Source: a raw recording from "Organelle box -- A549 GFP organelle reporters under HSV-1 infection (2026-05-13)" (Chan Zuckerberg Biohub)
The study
Live A549 human lung adenocarcinoma cells, each well carrying one of eight GFP-tagged organelle markers, are left uninfected or given mCherry-tagged herpes simplex virus 1 (HSV-1) at MOI 3 and imaged on a spinning-disk confocal.

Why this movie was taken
It is one of 15 infected fields with the RPL36 marker (8 uninfected fields, well A5, are the control); the collection records organelles and cell shape over infection, and nobody chose this field for what it shows. Top left: GFP-RPL36 (ribosomes), the archive's maximum projection, which may not span the whole cell depth. Top right: label-free phase, reconstructed from brightfield, one plane. Bottom left: viral mCherry, which fills infected cells, one plane. Bottom right: Hoechst (DNA), one plane. There are 8 frames, at 0, 3, 6, 9, 12, 15, 18 and 21 h after virus was added; 0.352 µm per pixel. Cells can move, divide or detach unseen between frames. Fluorescence is reduced in size and shown at fixed contrast with gamma 0.7; the brightest parts can saturate. Bleaching, drift and focus are not corrected. Fields of one well may overlap and are not independent replicates.

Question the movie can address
Do the ribosome marker, viral signal, nuclei and cell shape change over 21 h after virus is added and, if so, how and when?

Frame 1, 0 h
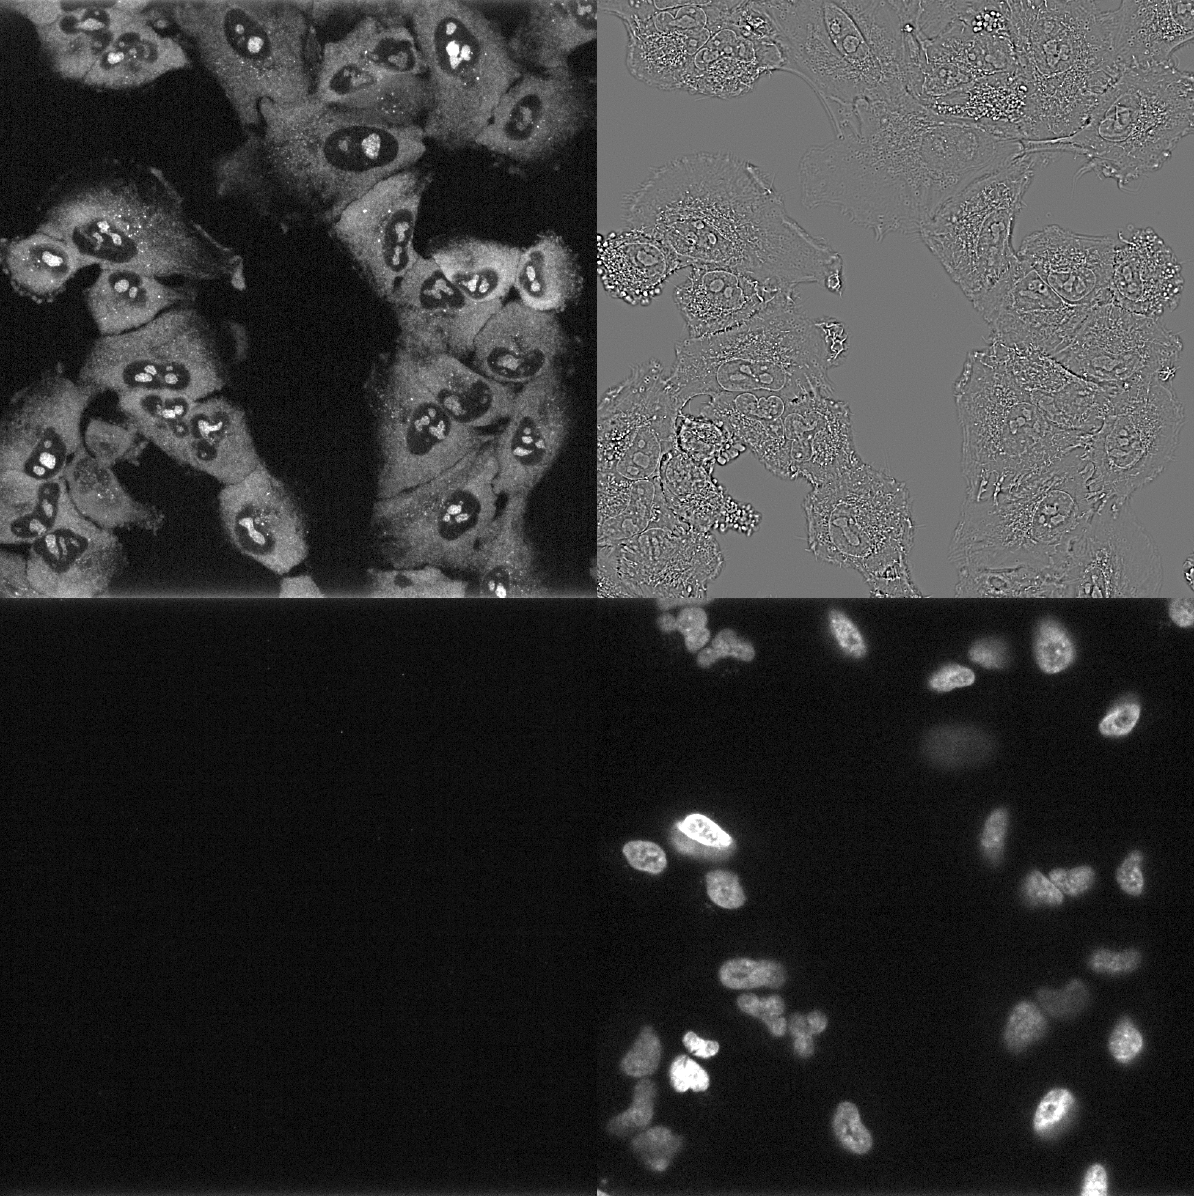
These A549 lung carcinoma cells are making ribosomes normally and show no sign yet of viral gene expression. RPL36 is a protein of the large ribosomal subunit: it is made in the cytoplasm, imported into the nucleus and assembled with rRNA in nucleoli, and the subunits are then exported to translate mRNA. GFP-RPL36 maps this route, with several bright nucleoli per nucleus, a dark nucleoplasm because little of the protein lingers there, and a diffuse cytoplasmic pool of what are probably mostly mature ribosomes.

HSV-1 tests this system because it replicates its DNA in the nucleus yet depends on host ribosomes. In other work, its replication compartments displace chromatin and disturb nucleoli, while its vhs protein degrades mRNA. Viral mCherry will report which cells express the virus; it is now at background apart from isolated specks, which uninfected fields also show. Absence of signal does not exclude virus already bound or entering.

The cells form spread, flat islands with open gaps, and the nuclei are oval or lobed, with Hoechst-poor nucleolar holes in several. Two small, blebbed cells lie side by side with compact, bright DNA and weak GFP without clear nucleoli. They are probably daughters of a division just completed, which have not yet decondensed their chromatin, rebuilt nucleoli or respread; paired daughters in uninfected fields look the same. Early death would also condense DNA and cause blebbing.

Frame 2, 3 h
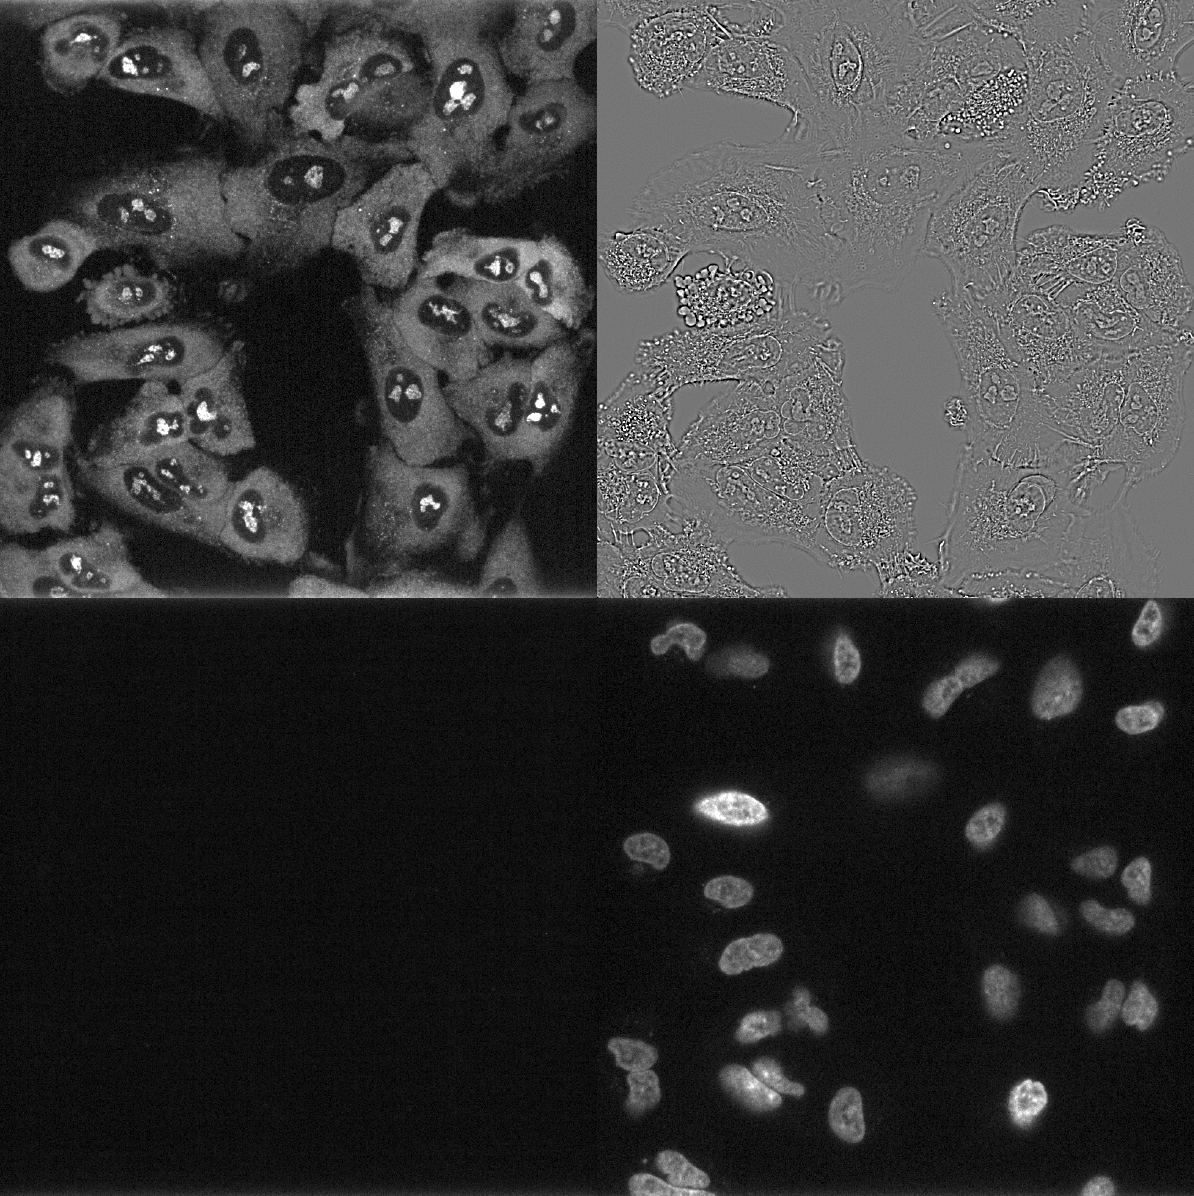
By 3 h the cells are still running ribosome assembly and migrating, and none has detectable viral expression, with mCherry at background throughout. Virus may already be inside: in other HSV-1 infections, immediate-early genes start within this window, before a reporter has accumulated enough to see.

GFP-RPL36 stays concentrated in nucleoli, with dark nucleoplasm and a filled cytoplasm, so the import-assembly-export route looks intact. Many nucleoli look somewhat brighter and more lobed. Nucleolar contrast does not rise in two uninfected fields over the same interval, but the change is small and could be field-to-field variation.

The islands rearrange: the large spread cell on the left now meets its central neighbour, bridging part of the gap. One cell just below it has contracted and blebbed, with a hazier nuclear boundary in GFP, yet its DNA is not condensed. This could be stress, loss of adhesion or early death. Its beaded neighbour has smoothed, so blebbing here can be reversible. The compact pair has probably respread: where it lay next to the lower-left island there are now two flat, adjoining cells with larger, paired nuclei, dark nucleoplasm and bright nucleoli, as expected of daughters that have re-entered interphase and restarted ribosome assembly.

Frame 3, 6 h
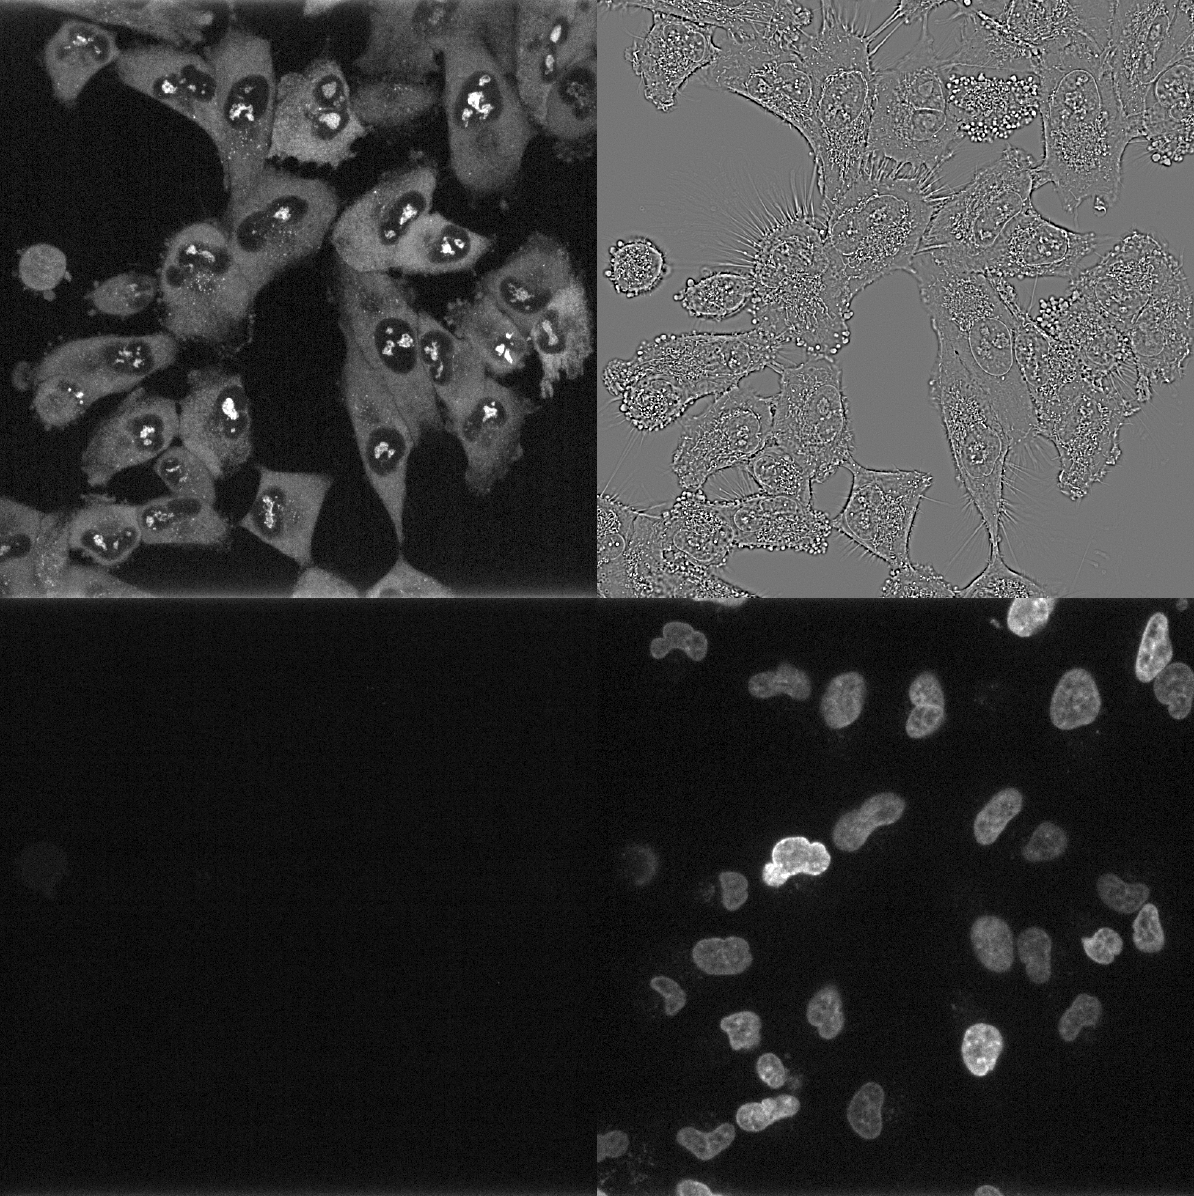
The cells are now losing spread area, and one gives the first viral signal. Cells covered about 73% of the field at 3 h and cover about 60% now, whereas two uninfected fields gain coverage over the same interval. The big cell that had reached across the gap has pulled in, leaving radiating retraction fibres, and its smooth, elongated nucleus is now lobed, probably because a less stretched cell flattens its nucleus less. Its central neighbour retracts too. HSV-1 is known to loosen adhesion and round cells. These cells lack detectable mCherry, but with the uninfected cells still spreading, early infection or infection-related stress is likelier than ordinary motility.

At the left edge, what is probably the previously smooth neighbour has rounded and blebbed, so its recovery did not last. Its GFP-RPL36 is now diffuse, without nucleoli or a dark nucleus, and its faint Hoechst shows no mitotic plate, favouring damage over division. Its mCherry is weak, about twice background, but no cell in the two uninfected fields, rounded and blebbed ones included, reaches that level; this is therefore probably early viral expression rather than autofluorescence. The blebbed cell beside it has shrunk further.

Elsewhere, nucleoli remain bright, so there is no field-wide loss of ribosome assembly sites.

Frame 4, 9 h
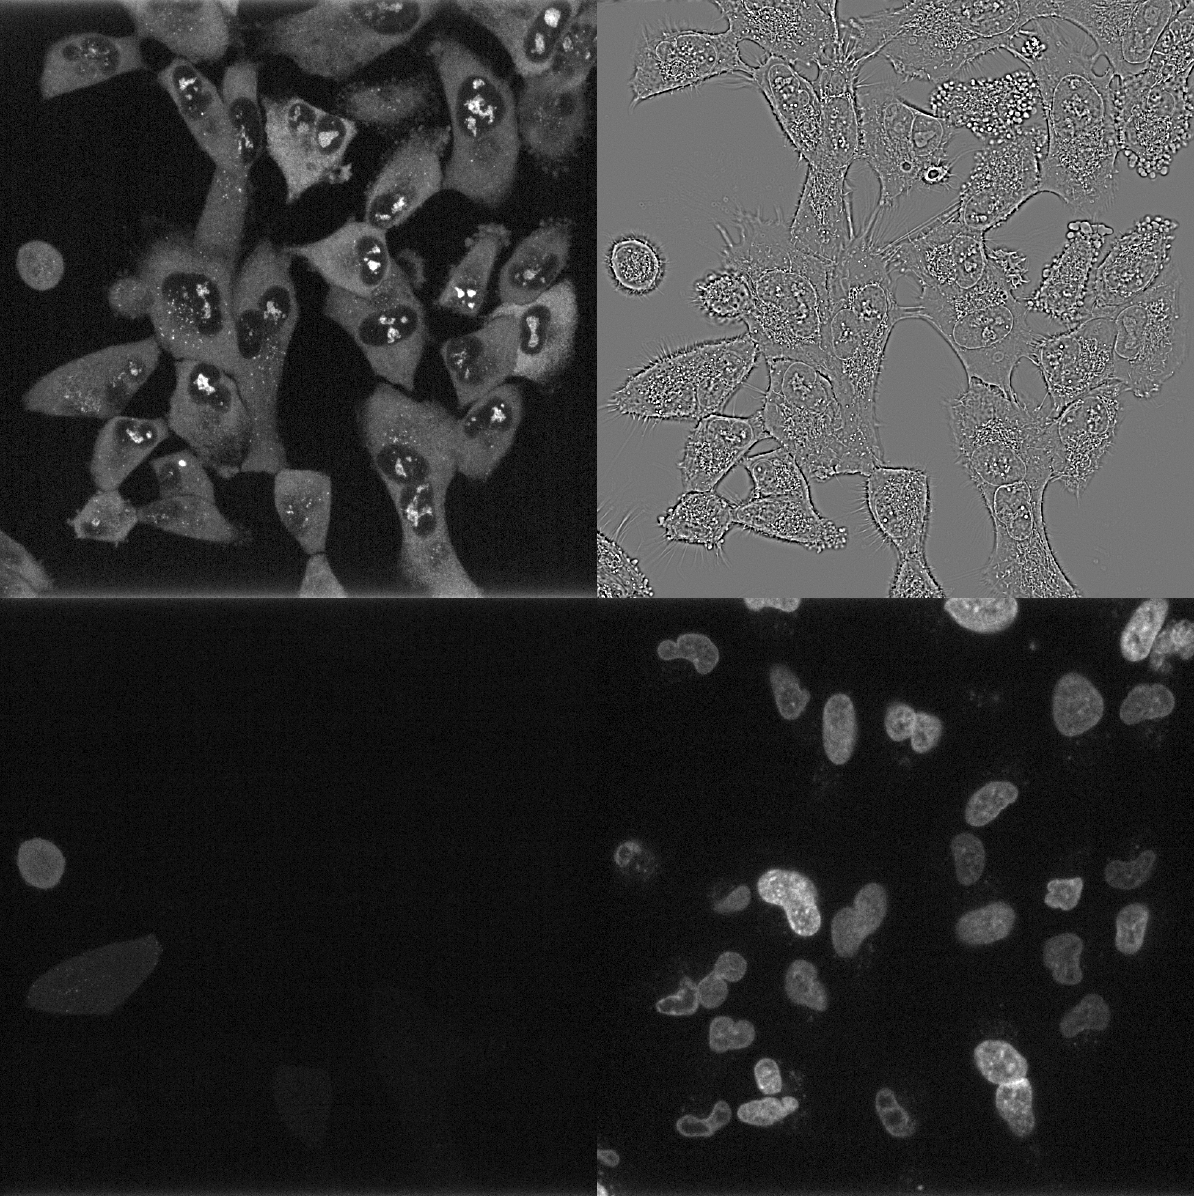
Viral gene expression is now established in a few cells, ribosome assembly sites are failing in the strongest of them, and the first cells have probably fused. The rounded cell at the left edge has gained about tenfold in mCherry.

The spindle-shaped cell below it is weakly positive. At 6 h two bodies with separate outlines, each with its own nucleus, overlapped here; now one outline with even background mCherry encloses both sets of nuclei, as expected if their membranes fused, and small mCherry granules already cluster around one nucleus. A cell near the lower edge is barely positive. In both, the 6 h nucleoli have shrunk to dim GFP-RPL36 remnants, and the nucleus no longer stands out dark against the cytoplasm. Hoechst outlines the lower cell's nucleus and one in the spindle around paler interiors. HSV-1 replication compartments are known to push chromatin aside this way, which would fit nucleolar disruption, though nothing here labels them. GFP entering the nucleoplasm could be unassembled or released RPL36.

On the lower right, a broad body now holds two touching nuclei and a trace of mCherry, still with compact nucleoli, so visible expression can precede nucleolar loss. Most mCherry-negative cells keep bright nucleoli, and the large retracted cell has respread, so its earlier retraction was reversible. Expression is asynchronous, and negative cells may still be infected.

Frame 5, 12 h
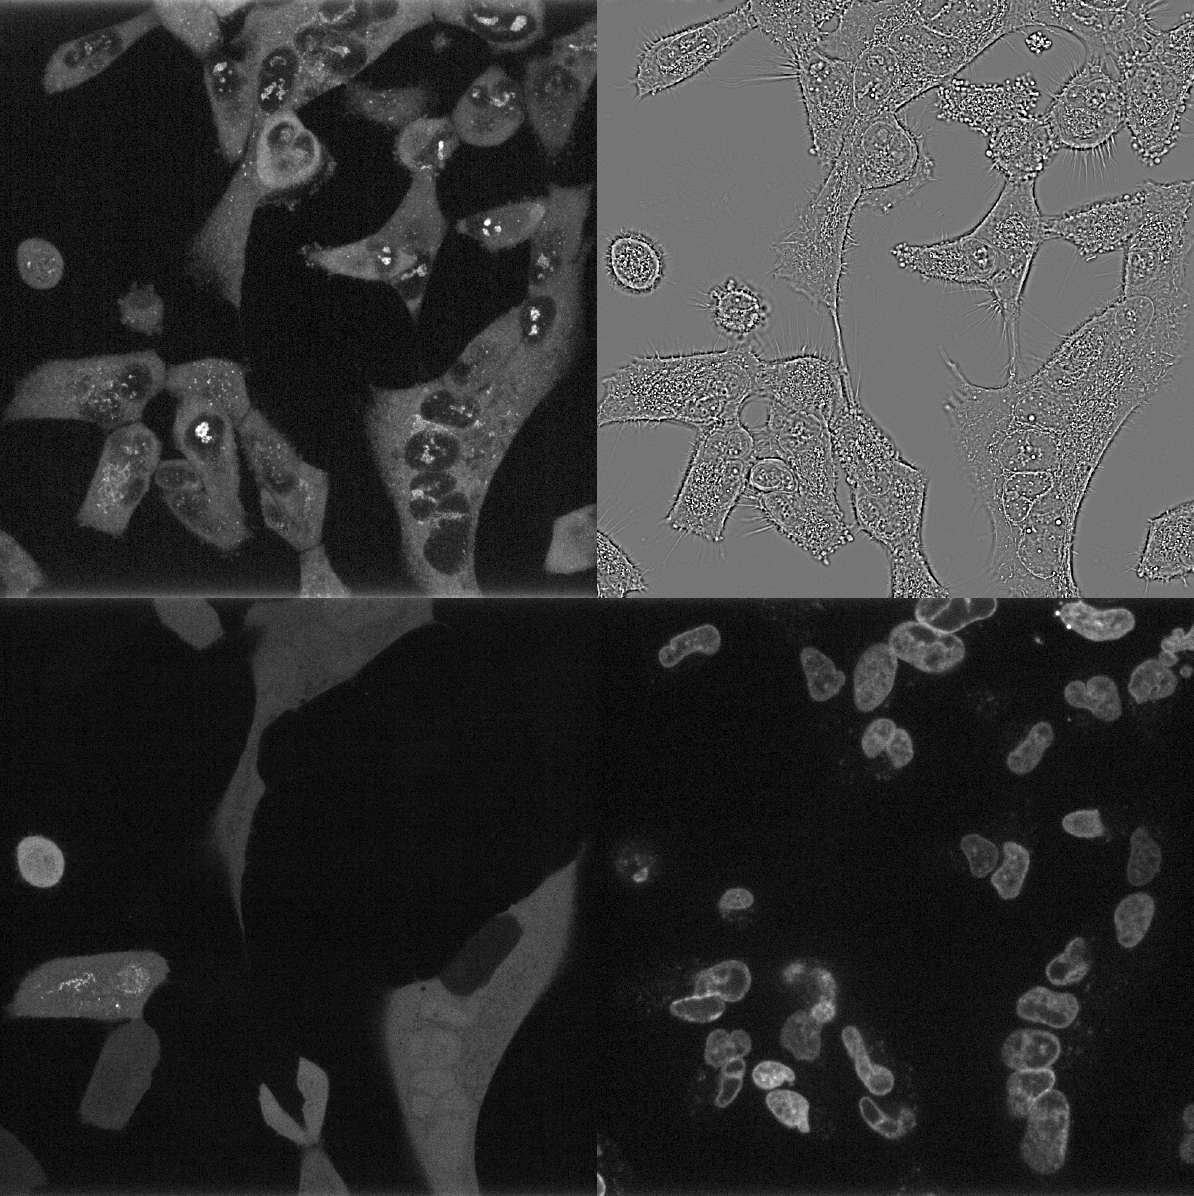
Cell fusion is now widespread, and infected neighbours are merging into syncytia, a known action of HSV-1 glycoproteins displayed at the cell surface. On the lower right, neighbours that differed in GFP-RPL36 brightness at 9 h have joined the body that already held two nuclei, giving one broad cytoplasm with even GFP and mCherry, a row of nuclei and few visible borders between them. A second mCherry-positive sheet with several nuclei has formed near the top. Mixing cytoplasm would spread viral proteins without waiting for each cell's own expression.

Chromatin is pushed into rims around paler interiors in several of these nuclei, and their nucleoli are becoming strands and fragments. These remnants need not be working nucleoli: in infected fibroblasts, newly made ribosomal protein is diverted to virus-induced nuclear chaperone domains (PMC12204162). One nucleus in the large syncytium keeps compact nucleoli and even chromatin, so it probably joined recently. Several altered nuclei remain dark in GFP, so nucleoplasmic filling, noted at 9 h, is not a uniform consequence.

The formerly spindle-shaped cell gains mCherry, and its granules, already present at 9 h, have grown into brighter clusters and strands, perhaps viral assembly or trafficking sites. The central island has broken up; its cells may have moved, fused or detached.

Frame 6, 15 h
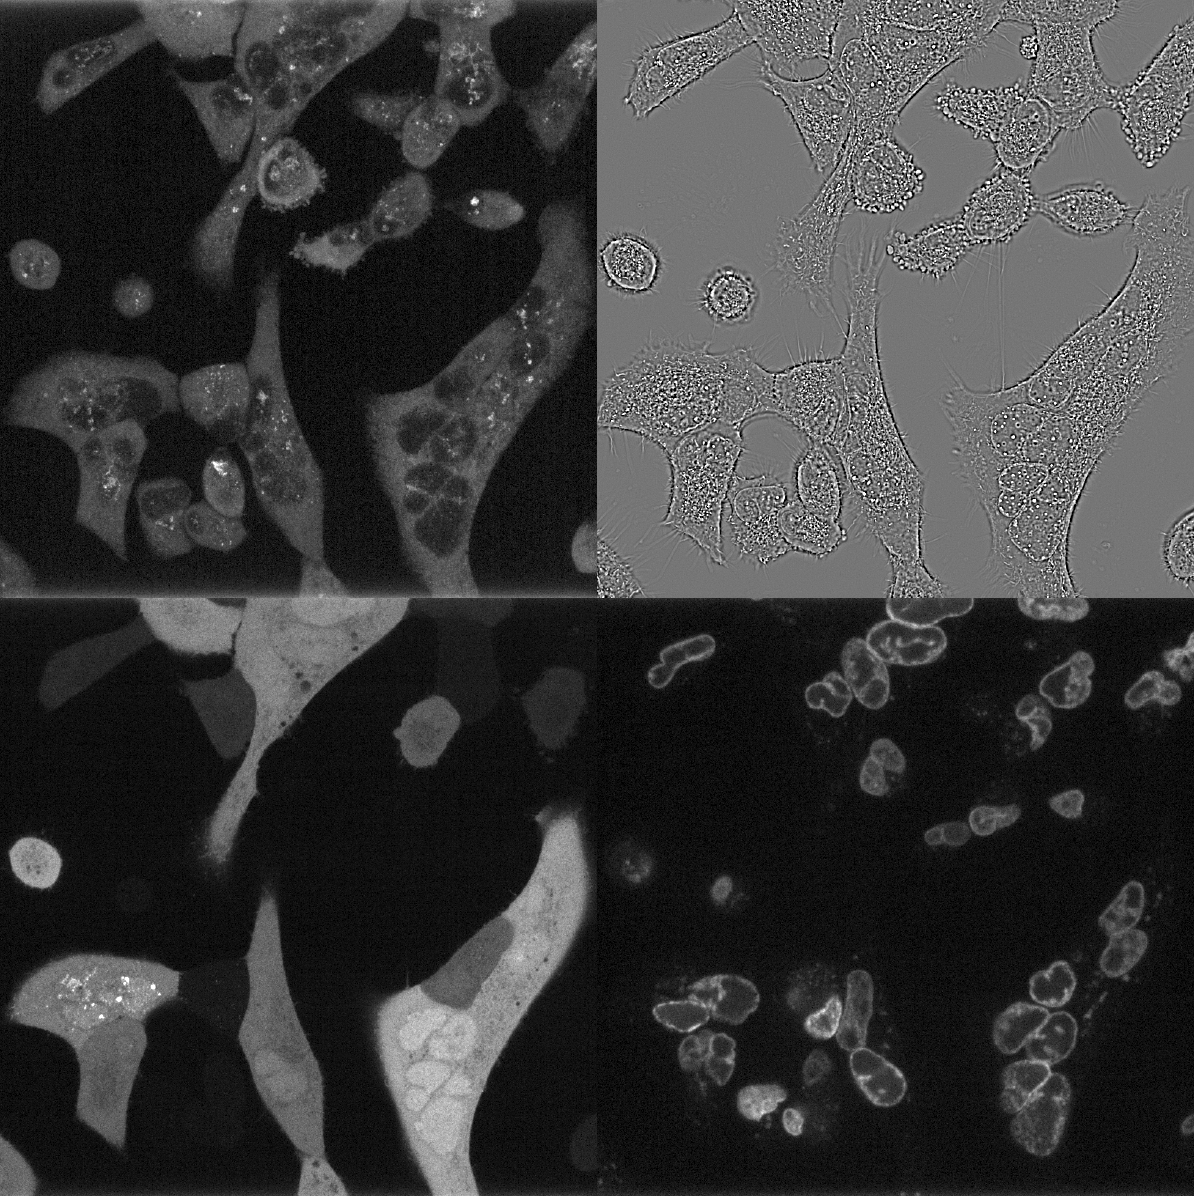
Infection is now in a phase of rapid viral protein accumulation. Both syncytia gain much more mCherry in these 3 h than before, and many of their nuclei exceed the cytoplasm, perhaps through nuclear retention or because organelles exclude mCherry from cytoplasmic volume. Faint signal in several upper cells marks newer expression.

Ribosome assembly sites collapse in parallel: the large syncytium's last nucleus with compact nucleoli now holds only GFP-RPL36 fragments, supporting its recent entry. Chromatin lines the rims of most infected nuclei, as expected if replication compartments fill their interiors.

One nucleated territory bordering that syncytium keeps a sharp edge and lower mCherry, so an intact membrane still separates it despite its own rising signal. Below the top sheet, a continuous mCherry-positive cell with two nuclei has probably formed by fusion.

The former spindle cell's granules grow brighter and coarser. In the shrinking, blebbed central cells nucleoli fade without detectable mCherry, from early infection or stress; a few negative cells retain compact nucleoli.

